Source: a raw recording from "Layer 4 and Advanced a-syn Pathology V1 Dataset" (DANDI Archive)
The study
Alpha-synuclein preformed fibrils, which seed Lewy-like aggregates, were injected into mouse primary visual cortex (V1). Neuronal calcium was then imaged in vivo: layer 4 at 3-6 months after injection, and another mouse line at an advanced stage.

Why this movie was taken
It is one of many runs collected to follow V1 activity, not chosen for what it shows. Live Scnn1a-Cre:GCaMP8s mouse 1780, 5 months after injection; the file does not say whether it received fibrils or was a control. Two-photon imaging of GCaMP8s, targeted mainly to layer 4 excitatory neurons; it brightens when they fire and does not label aggregates. The run is labelled DG, read as drifting gratings; stimulus times are not stored. Left: fluorescence, fixed contrast. Right: same field, dF/F above each pixel's 30th percentile in this clip, black 0% to white +92%; fine speckle is noise, embossed edges are tissue motion. Excerpt of raw frames 619-1218 of 1500 at 10 Hz, 4 averaged per frame: 150 frames, 0.4 s apart, 0-59.6 s on the clip's own clock. Rigidly aligned (largest shift 2 px) and smoothed; no bleaching correction stated. Fast events are blurred by averaging; spatial scale not recorded; view may be rotated or mirrored.

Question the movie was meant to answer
Which labelled cells change in calcium signal during the visual stimulation run, when, and how are these changes distributed across the field and time?

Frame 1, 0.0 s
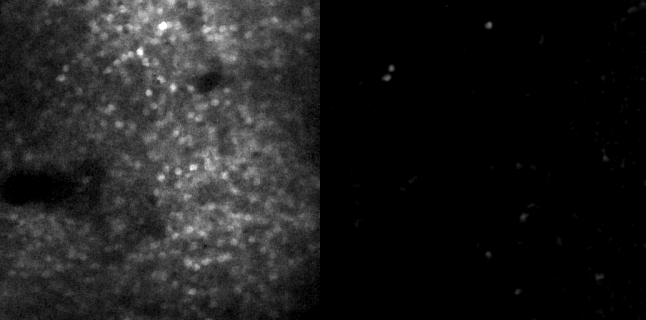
These are excitatory neurons of mouse primary visual cortex, mostly in layer 4, the main cortical target of visual input relayed by the thalamus. Their small round somata pack the tissue, and the dark, cell-free gaps are probably blood vessels, either in the plane or shadowing it from above. When a neuron fires, calcium enters through voltage-gated channels and binds GCaMP8s, which brightens within tens of milliseconds and fades more slowly. Drifting gratings should drive each cell mainly at its preferred orientation and direction, so different subsets should take turns. The wider study asks whether alpha-synuclein pathology disturbs this activity; this mouse's treatment is unknown and aggregates are unlabelled, so the clip alone cannot answer that.

At this moment the network is mostly quiet. Only a few scattered somata sit above their own baseline: two neighbours near the upper left of the tissue, the brightest cell near the top, and several weaker cells lower down. The close-up region is almost silent although it holds many labelled neurons. Several neurons with strong raw fluorescence show no dF/F rise, so their brightness probably reflects indicator level or steady resting calcium. Whether the gratings are on now, or the active cells are firing spontaneously, cannot be told.

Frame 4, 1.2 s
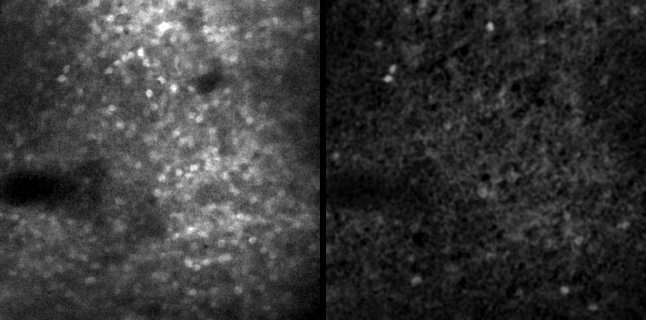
The network is leaving its quiet state through a weak, shared rise rather than strong firing in a few cells. Faint dF/F grows stepwise across the tissue from 0.4 to 1.2 s, filling the space between somata while the vessel-like gap at the left stays dark. This diffuse signal probably comes largely from neuropil, the labelled neurons' dendrites and local axons, plus out-of-focus cells, so it reports summed population activity. In mouse V1, neuropil responds to moving gratings, more reliably than single somata do (PMC5519560, layer 2/3).

On top of it, a few somata stand out. The upper-left pair and the top cell stay raised throughout, while several weak lower cells active at the start fade into the background and others emerge, including one near the centre and two toward the bottom. The active subset is therefore changing.

Grating onset could produce such a rise, but so could arousal or running. The tissue moved by less than one pixel and every region brightened together, so a focus change is unlikely to be the main cause.

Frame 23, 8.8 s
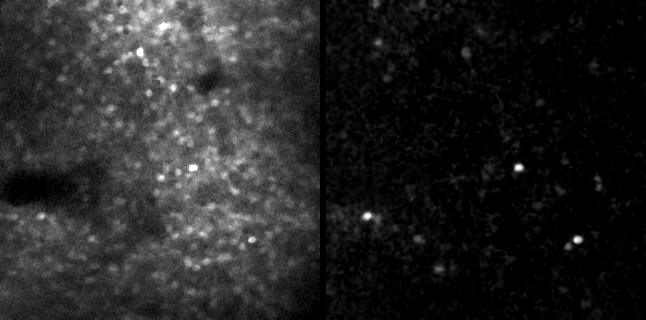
The population has produced another broad event, in two pulses, and then shifted to sparse, strong firing in a changing set of neurons. The first diffuse rise lasts to 2.8 s and is gone at 3.2 s. A second begins at 4.0-4.4 s, concentrated in the central tissue, drops at 4.8 s, and returns at 5.6-6.0 s as large as the first, strongest at lower right. It then stays low to 8.8 s. Regionally shaped neuropil activity explains these pulses better than a focus change would.

Individual neurons take turns: one near the bottom peaks around 2.0-2.4 s, several central and right-hand cells at 4.4-4.8 s, and an adjacent pair near the right edge at 5.6-6.0 s. A central neuron fires strongly by 7.6 s and stays bright at 8.8 s; a cell below the left vessel-like gap joins it from 8.4 s. The lower-right neuron rises at 4.4 s, falls, then recovers from 8.4 s, so it is recruited twice, 4 s apart.

The right-edge pair fades over about 2-3 s, longer than GCaMP8s typically needs after one spike, suggesting bursts or continued firing. Successive gratings could produce this turnover, but so could spontaneous activity.

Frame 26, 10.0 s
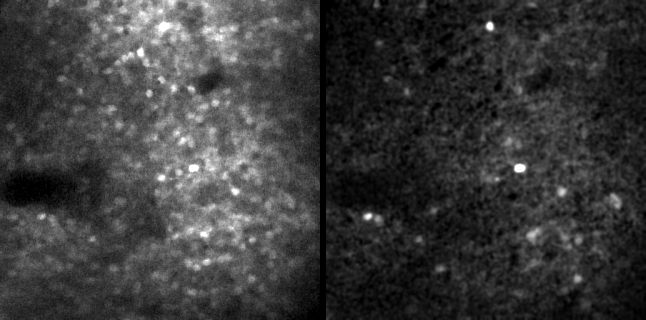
The network is being recruited broadly again, this time on top of firing that is already strong in a few neurons. From 9.2 to 10.0 s a diffuse dF/F rise returns through the tissue, strongest in the central and right-hand part, while the left vessel-like gap stays dark. It peaks about 4 s after the last large rise, which itself peaked about 4 s after the first, so the event recurs at a spacing that a repeating stimulus could set.

Individual neurons follow separate courses. A cell near the top switches on abruptly at 9.6 s and stays bright. The central neuron dips slightly at 9.2 s and then returns to the display ceiling, so it is probably still firing, although its broader signal at 10.0 s may include a touching neighbour. The lower-right neuron fades over about 1.2 s, as expected when firing slows and calcium is cleared, and the cell below the left gap stays active.

By 10.0 s a loose group of lower-right somata brightens together, including one that fired at 4.4 s. Shared visual drive or a change in arousal could recruit them.

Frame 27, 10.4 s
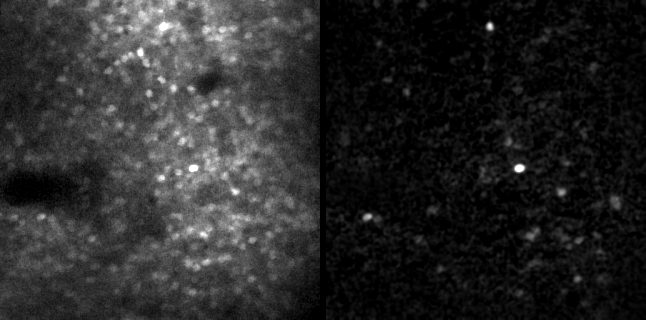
The broad wave ends abruptly while the most active neurons keep their calcium high. Diffuse dF/F across the tissue falls close to baseline within one 0.4 s step, so shared activity in dendrites, axons and out-of-focus cells has probably dropped. GCaMP8s can follow such a fall: its half-decay was about 0.2 s in fly visual neurons (PMC10060165). The tissue barely moves and its structure is unchanged across this step, so a return to an earlier focus is not needed to explain it.

The central neuron still saturates the display, consistent with continued firing. The top cell and the cell below the left vessel-like gap dim but remain clearly active, and the latter's weaker neighbour fades.

The lower-right group and the right-edge pair also weaken without disappearing. Part of their apparent recruitment at 10.0 s was therefore probably the shared background, but their remaining signal suggests modest firing of their own, or calcium still being cleared.

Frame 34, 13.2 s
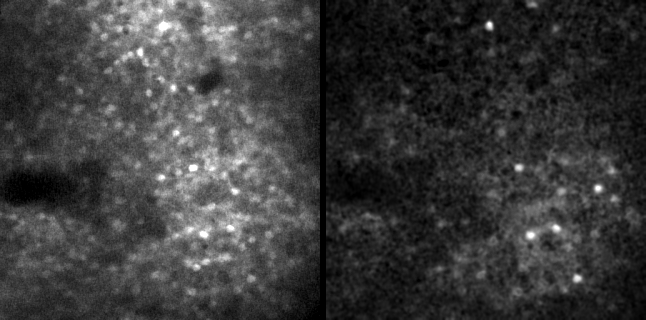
The population quiets, then a new group of neurons is recruited in the lower right. Through 12.0 s the lower-right group and the cell below the left vessel-like gap fade towards baseline, as expected when firing slows and calcium is cleared. The central neuron stays brightest until then and dims from 12.4 s, probably because its firing has slowed, while the top cell weakens by 11.6 s and recovers from 12.4 s.

Another diffuse rise appears in one step at 12.4 s. It is first widespread, and by 13.2 s it is strongest among the lower-right cells, a regional build-up that favours real neuropil activity. Together with the rises at 1.6, 5.6 and 10.0 s, it keeps broad recruitment near one event every 4 s.

A right-hand neuron, one of the earlier right-edge pair, fires strongly by 12.8 s without its partner; two neighbouring lower cells and a lower-right neuron follow abruptly at 13.2 s. This staggered onset could reflect a new grating driving cells with shared preferences, though spontaneous local activity is not excluded.

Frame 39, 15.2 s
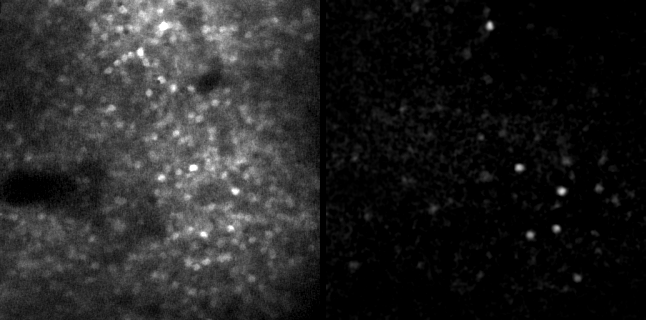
The lower-right ensemble reaches its peak and then winds down, its members staggered rather than synchronous. The first right-hand neuron is already fading by 13.6 s, just as a neuron between it and the central cell switches on, reaching its maximum at 14.0 s. That neuron also fired at 4.4 and 10.0 s, so it is recruited once more by a broad event. The central neuron, which had dimmed, strengthens again, so it has probably resumed firing. The two lower neighbours stay strong through 14.0 s, and a cell just below the newly active neuron brightens briefly.

From 14.4 s these neurons dim without a new strong group replacing them, as expected when firing slows and calcium is cleared. Five, including the top cell, still stand out at 15.2 s, so their drive has probably lasted longer.

Diffuse signal spreads beyond the lower right by 13.6–14.0 s, then falls in steps to near baseline. Its last drop coincides with dimming of all the bright somata, so shared background may exaggerate their decline. The sequence fits a passing visual response, and its 4 s spacing from the event at 10.0 s supports that, although spontaneous activity remains possible.

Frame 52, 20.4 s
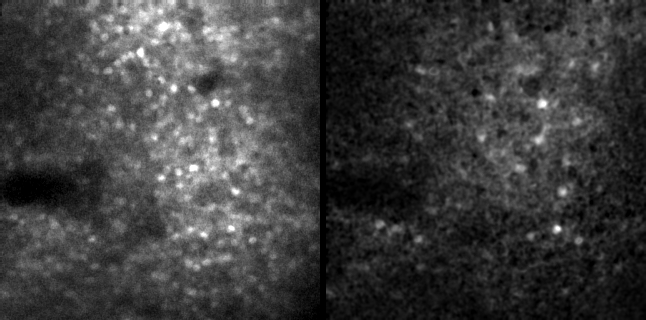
The network produces one brief broad pulse, falls nearly silent, then enters its strongest diffuse rise so far. From 15.2 s the lower-right ensemble keeps fading, but the top cell, both lower neighbours' left member and the neuron beside the central cell recover at 16.4–16.8 s. The top cell thus peaks near 10.0, 14.0 and 16.8 s and dips between, so its activity of about 9 s is a series of responses rather than one unbroken burst.

At 18.0 s diffuse signal rises across the whole tissue and is gone within 0.4 s, with little strong somatic firing beyond the top cell. The top cell then declines, and by 19.6 s almost nothing exceeds baseline. Small tissue movements between 18.8 and 20.4 s may contribute to that silence and may reflect a change in behaviour.

At 20.4 s neuropil signal rises widely, strongest in the upper-central and right tissue, while both vessel-like gaps stay dark. A neuron just below the smaller gap now fires strongly and stands out in raw fluorescence too; a lower neighbour rejoins and a small group below the left gap is recruited. Somata that stay dark within the brighter neuropil are probably silent neurons. A grating or arousal could drive the event.

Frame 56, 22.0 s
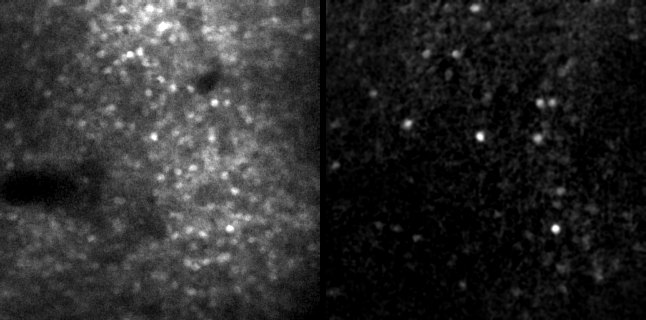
The strongest wave peaks at 20.8 s and resolves into sparse, strong firing as the shared signal fades. By 20.8 s the neuron below the smaller vessel-like gap is joined by its adjacent neighbour, and a neuron at the left edge of the densely labelled zone rises sharply. A cell farther left climbs more gradually to 21.6 s. The near-side-by-side pair rises and dims almost together, suggesting common input or similar tuning, though proximity alone does not show that they are connected.

The left-edge neuron and the lower neighbour remain strongly bright at 22.0 s, so they are probably still firing. The lower neighbour also belonged to the ensemble at 13.2 s, and the left-edge neuron fired briefly at 14.0 s, so parts of that ensemble are reused. The small group below the left gap fades, while cells near the top appear from 20.8 s onward, so recruitment is still turning over.

Diffuse signal falls over about 1.2 s, slower than after 10.0 s, which fits declining neuropil activity. The cells' different time courses argue that shared background or focus alone cannot explain the response. A grating or arousal remains possible.

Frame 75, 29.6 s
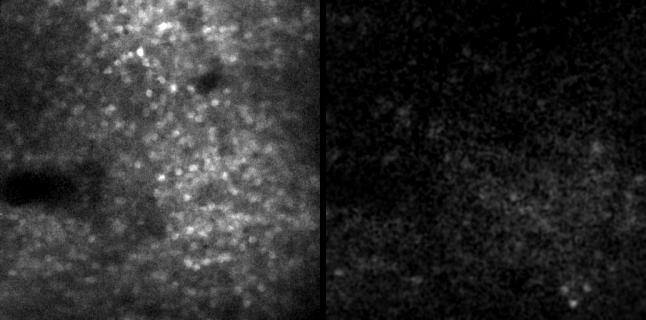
The sparse ensemble winds down while two further broad waves pass, and weak activity then remains in another region. At 23.2 s neuropil signal is minimal, yet several somata stay bright, so their firing outlasts the shared signal. The left-edge neuron and the lower neighbour then fade by about 26 s, as expected when firing slows and calcium is cleared, while a cell farther left is active at 24.4–25.6 s.

The pair below the smaller vessel-like gap separates: one member dims by 24.4 s, then fires strongly at 25.6 s without its partner. This weakens the earlier suggestion of common input or similar tuning.

The wave at 25.6–26.0 s is strongest in upper and right tissue; somata that stay dark within it are probably silent cells surrounded by active neuropil. Almost everything is quiet at 27.2 s. A larger wave then covers the tissue at 28.8 s and collapses within 0.4 s, recruiting almost no strong somatic firing, so shared input can rise without driving many of these neurons to fire hard. By 29.6 s faint neuropil signal favours the lower right, where three clustered neurons brighten, one of them active since 28.4 s. A grating change or spontaneous activity could explain it.

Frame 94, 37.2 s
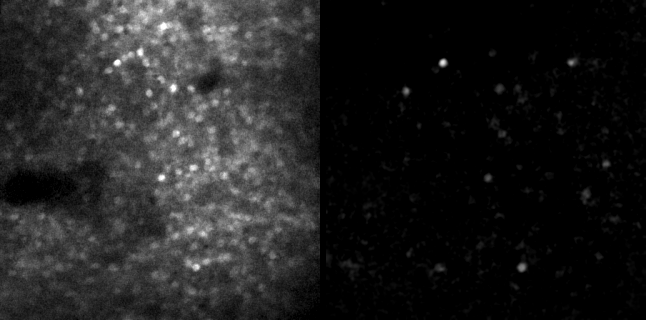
The network passes through near-silence and another broad wave, then returns to sparse firing, with one upper neuron following its own course. The lower-right trio is reduced to one active member by 30.8 s. At 32.0 s nearly everything is quiet, but a neuron in the upper chain of bright somata is already active, before the wave appears. It saturates the display from 34.4 s and is still bright at 37.2 s, so it probably keeps firing for several seconds.

From 32.8 s neuropil signal rises widely, peaking at 33.6 s, and scattered neurons join, including one to the left of the chain, a different cell from the earlier left-edge neuron. Selective somatic brightening points to real firing. Most of these cells fade by 36.0 s.

A smaller diffuse rise follows at 36.4–36.8 s. The neuron left of the chain, an upper-right cell and a lower neuron all refire with it and remain visible at 37.2 s, after the neuropil signal has gone. Their second response comes about 3 s after the first, as repeated grating drive of similarly tuned cells could produce, though spontaneous reactivation is possible.

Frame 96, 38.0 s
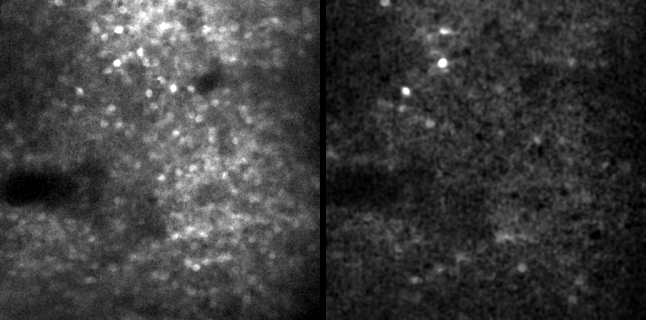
Another broad wave begins while two upper-left neurons are already firing. The neuron left of the chain strengthens from 37.2 to 37.6 s, when neuropil signal is barely raised, and both it and the upper-chain neuron saturate the display at 38.0 s. Their firing therefore starts before the wave, and shared background may add to their final step.

The other active neurons take a different course: the upper-right cell, the lower neuron and several weak central cells dim by 37.6 s, probably as firing slows and calcium is cleared. At 38.0 s a cell near the top brightens abruptly and a few weaker ones appear below the left-hand neuron, so recruitment now favours the upper left.

The diffuse rise comes mostly in one 0.4 s step and spares the left vessel-like gap. The tissue shifts by less than half a pixel, too little to account for so uniform a brightening. This peak comes about 4 s after the one at 33.6 s. With those near 1.6, 5.6, 10.0, 14.0 and 18.0 s it falls close to a 4 s beat, a regularity expected of a repeating grating sequence, although stimulus times are not stored.

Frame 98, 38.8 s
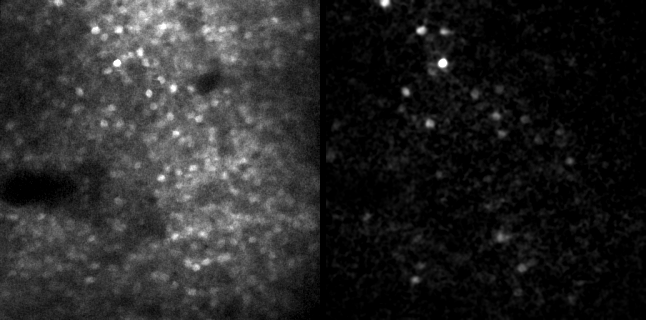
The wave collapses within one 0.4 s step, while recruitment of individual neurons continues and spreads. Diffuse dF/F is mostly gone by 38.4 s and minimal at 38.8 s. As after the wave at 10.0 s, the tissue's structure does not change across the drop, so falling neuropil activity is the likelier cause than settling focus.

The upper-chain neuron still saturates the display, so it is probably still firing. The neuron to its left is still bright at 38.4 s, then dims clearly, as expected when firing slows and calcium is cleared. A neuron beside the top cell turns on abruptly at 38.8 s and also becomes prominent in raw fluorescence. A cell at the upper border and one below the left-hand neuron strengthen at the same step.

Several central neurons below the smaller vessel-like gap also brighten weakly, after the shared signal has fallen, so background does not explain them. Their staggered recruitment could reflect a new grating or spontaneous activity.

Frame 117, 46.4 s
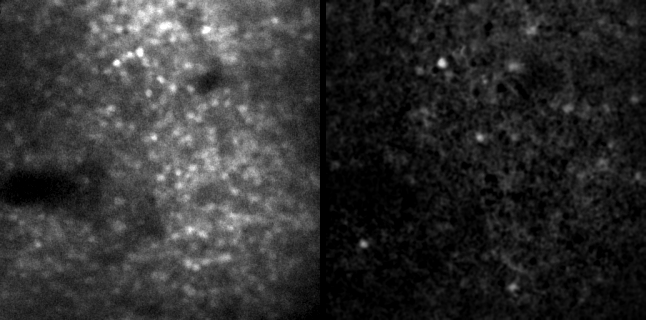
The network stays sparsely active through two more broad waves while one neuron outlasts every other cell. The upper-chain neuron, already active at 32.0 s, stays at or near saturation through 45.2 s and dims from 45.6 s, so it has probably kept firing for about 13 s. Its chain neighbours stay bright in raw fluorescence, which argues against focus loss alone and for slowing firing. So long a response spans about three of the 4 s recruitment cycles and is hard to explain by one brief, tuned visual response.

Most top and central neurons have faded by 41.2 s, when neuropil signal is nearly absent. At 41.6–42.4 s a broad wave returns, as large at its 42.0 s peak as many earlier ones. The neuron left of the chain fires strongly with it, as it did at 34.0 and 38.0 s, so it responds in three successive cycles. A lower neuron also fires strongly; both have faded by 44.0 s, consistent with short bursts.

Diffuse signal falls, then returns at 44.8–46.0 s with little strong somatic firing. By 46.4 s a few central and lower neurons are active as it wanes. Somata soften at 46.4 s, so a small movement may contribute there.

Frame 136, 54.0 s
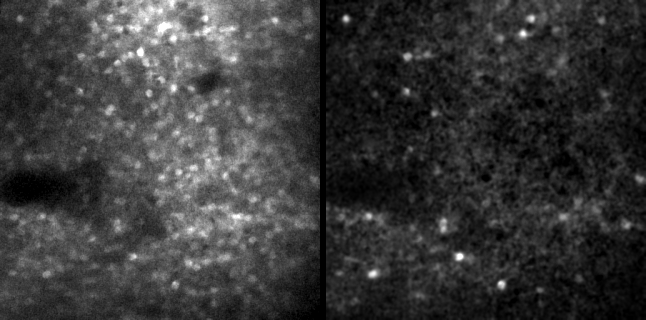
Firing passes to a new upper group, the network falls nearly silent, and a broad wave then recruits lower neurons. The long-active upper-chain neuron is close to baseline by 47.6 s. From 46.8 to 48.0 s upper-right and top cells, one cell just above the smaller vessel-like gap and the neuron at the left margin of the dense zone become bright, and at 48.8 s an adjacent chain member fires strongly. The left-margin neuron is the one that fired at 20.8 s, so it is recruited again in different company. Most dim by 50.4 s, as expected when firing slows and calcium is cleared, and only a weak diffuse rise accompanies that decline.

At 51.6 s nearly everything is dark, although somata stay sharp in raw fluorescence, so gross defocus is unlikely. At 52.4 s upper-right and top cells brighten and an upper-left corner cell joins, with a weak diffuse rise; at 52.8 s they outlast it.

From 53.6 s strong diffuse signal returns, sparing the left gap, and by 54.0 s several neurons below that gap light up, three strongly. The tissue hardly moves here, and such selective brightening favours real firing, either grating-driven or arousal-related.

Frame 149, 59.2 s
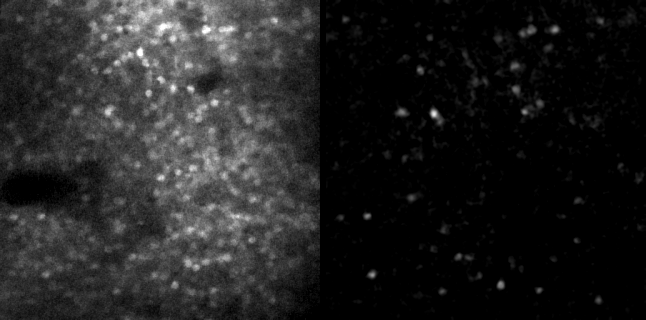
Firing spreads from the lower neurons to cells around the smaller vessel-like gap, and then the population quiets. The diffuse signal stays moderately raised to 56.4 s as the upper cells fade, but the three strong lower neurons stay bright. One dims by 55.6 s while another peaks, so they share recruitment but not a single time course.

At 55.6 s a neuron just below the smaller gap fires strongly and fades over 1–2 s, as a short burst would. It also fired at 20.8 and 25.6 s; its side-by-side partner stays near baseline now, so the two do not respond as a unit. A neuron left of the dense zone builds up instead, nearing saturation by 56.0 s. Diffuse signal dips at 56.8 s and returns at 57.2 s, almost as strong as at 53.6 s and about 4 s after it. Two cells beside the gap, another neighbour below it and several lower cells brighten with this return.

By 59.2 s neuropil signal is almost absent, yet the neuron left of the dense zone remains clearly active, so it is probably still firing. Across the minute, broad recruitment has recurred close to every 4 s while the firing subset kept changing. This is expected of grating cycles, but without stimulus times no response can be assigned to a grating.

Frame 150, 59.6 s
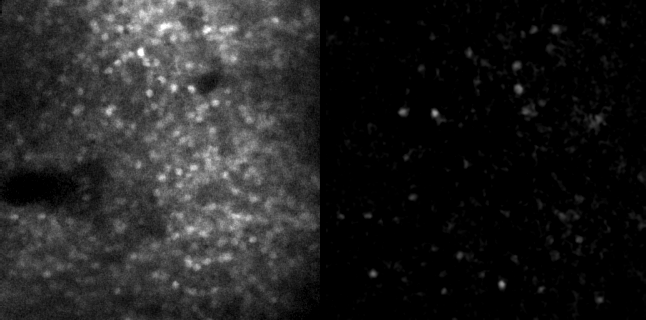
The population stays in its low-activity state, with no new strong ensemble and almost no neuropil signal as the clip ends. The neuron left of the dense zone is still among the most active cells but loses about a third of its signal, probably because its firing is slowing or has just stopped. GCaMP8s usually loses much of its signal within a few hundred milliseconds once spikes stop, so one 0.4 s step cannot separate weaker firing from calcium simply being cleared.

Its neighbour farther left, the two cells beside the smaller vessel-like gap and one lower neuron largely hold their moderate signals, while the cells just below that gap, the one below the left gap and several near the top weaken. This uneven fading fits neurons ending their bursts separately rather than a shared shutdown. The few faint new spots are close to the noise and do not show fresh recruitment. The clip therefore ends between broad waves, about 2 s after the last one peaked, with residual activity in scattered cells.

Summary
Excitatory neurons of mouse visual cortex, mainly in layer 4, receive visual input relayed by the thalamus and respond selectively, so only a subset should fire strongly at once. Their spikes admit calcium, which GCaMP8s reports. Here sparse somatic firing moved among cells while broad, diffuse rises, probably neuropil, recurred about every 4 s (near 1.6, 5.6, 10.0, 14.0, 18.0, 20.8, 25.6, 28.8, 33.6, 38.0, 42.0, 45.6, 53.6 and 57.2 s, with weaker or split ones between). The rhythm is not perfect: the 20.8 and 28.8 s rises are off the beat and the one near 50 s is weak.

A central neuron fired strongly from 7.6 s and still saturated the display at 10.4 s, after the diffuse signal collapsed. A lower-right ensemble followed at 12.8–15.2 s, then scattered neurons and a side-by-side pair at 20.4–22.0 s. One upper-chain neuron stayed active from about 32 to 46 s, while others joined at 38.0–38.8 s. An upper group fired at 46.8–49 s. Near-silence intervened, for example at 19.6, 27.2 and 51.6 s. Lower neurons dominated at 54.0 s, and only scattered moderate activity remained at 59.6 s.

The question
The movie answers this partly. It shows which neurons change and when: the central and top cells at 10.4 s, the side-by-side pair and others at 22.0 s, the upper-chain neuron and its upper-left companions at 38.8 s, and weaker scattered cells at 59.6 s. Changes are sparse, spread across the field and sometimes locally clustered. Some neurons return in successive waves: one lower-right cell at 4.4, 10.0, 14.0, 16.4 and 20.8 s, the top cell near 10.0, 14.0 and 16.8 s, and the cell left of the chain at 34.0, 38.0 and 42.0 s. The 4 s rhythm of the shared signal very probably reflects the grating sequence. A run from another mouse shows the same period strongly, and across six runs of the dataset, most with a weaker rhythm, the 4 s component falls at a similar phase counted from the start of recording. Stimulus times are still missing, so neither grating onset nor any cell's preferred direction can be assigned. Treatment is unknown, so no pathology effect can be inferred. Movement was under one pixel and did not follow the diffuse rises.

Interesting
1. The upper-chain neuron stayed bright for about 13 s, across roughly three 4 s cycles, whereas the top cell's 9 s of activity broke into repeated peaks. The first could mean sustained drive, arousal-linked firing or abnormal excitability; the second looks like repeated responses. I am confident of the time courses, not their cause. Repeated trials with stimulus times, spike inference or targeted recording, and later aggregate staining in mice of known treatment would test this.

2. Strong somatic firing and diffuse signal often separated: firing outlasted it at 10.4 and 23.2 s and preceded it at 32.0 s, while the waves at 18.0 and 28.8 s recruited few strong somata. Shared input may therefore set when the network is receptive, and tuning which cells fire. My confidence is moderate: quiet somata rose less than the tissue around them, which favours neuropil over a common change in illumination, but the latter is not excluded. A calcium-insensitive reference fluorophore, and pupil and running records, would help.

3. The side-by-side pair rose together at about 20.8–22.0 s, but one fired without the other at 25.6 and 55.6 s. They may share some inputs without matching tuning. Confidence is low from three episodes. Tuning curves, trial-to-trial correlations and paired recordings would test shared input or connection.

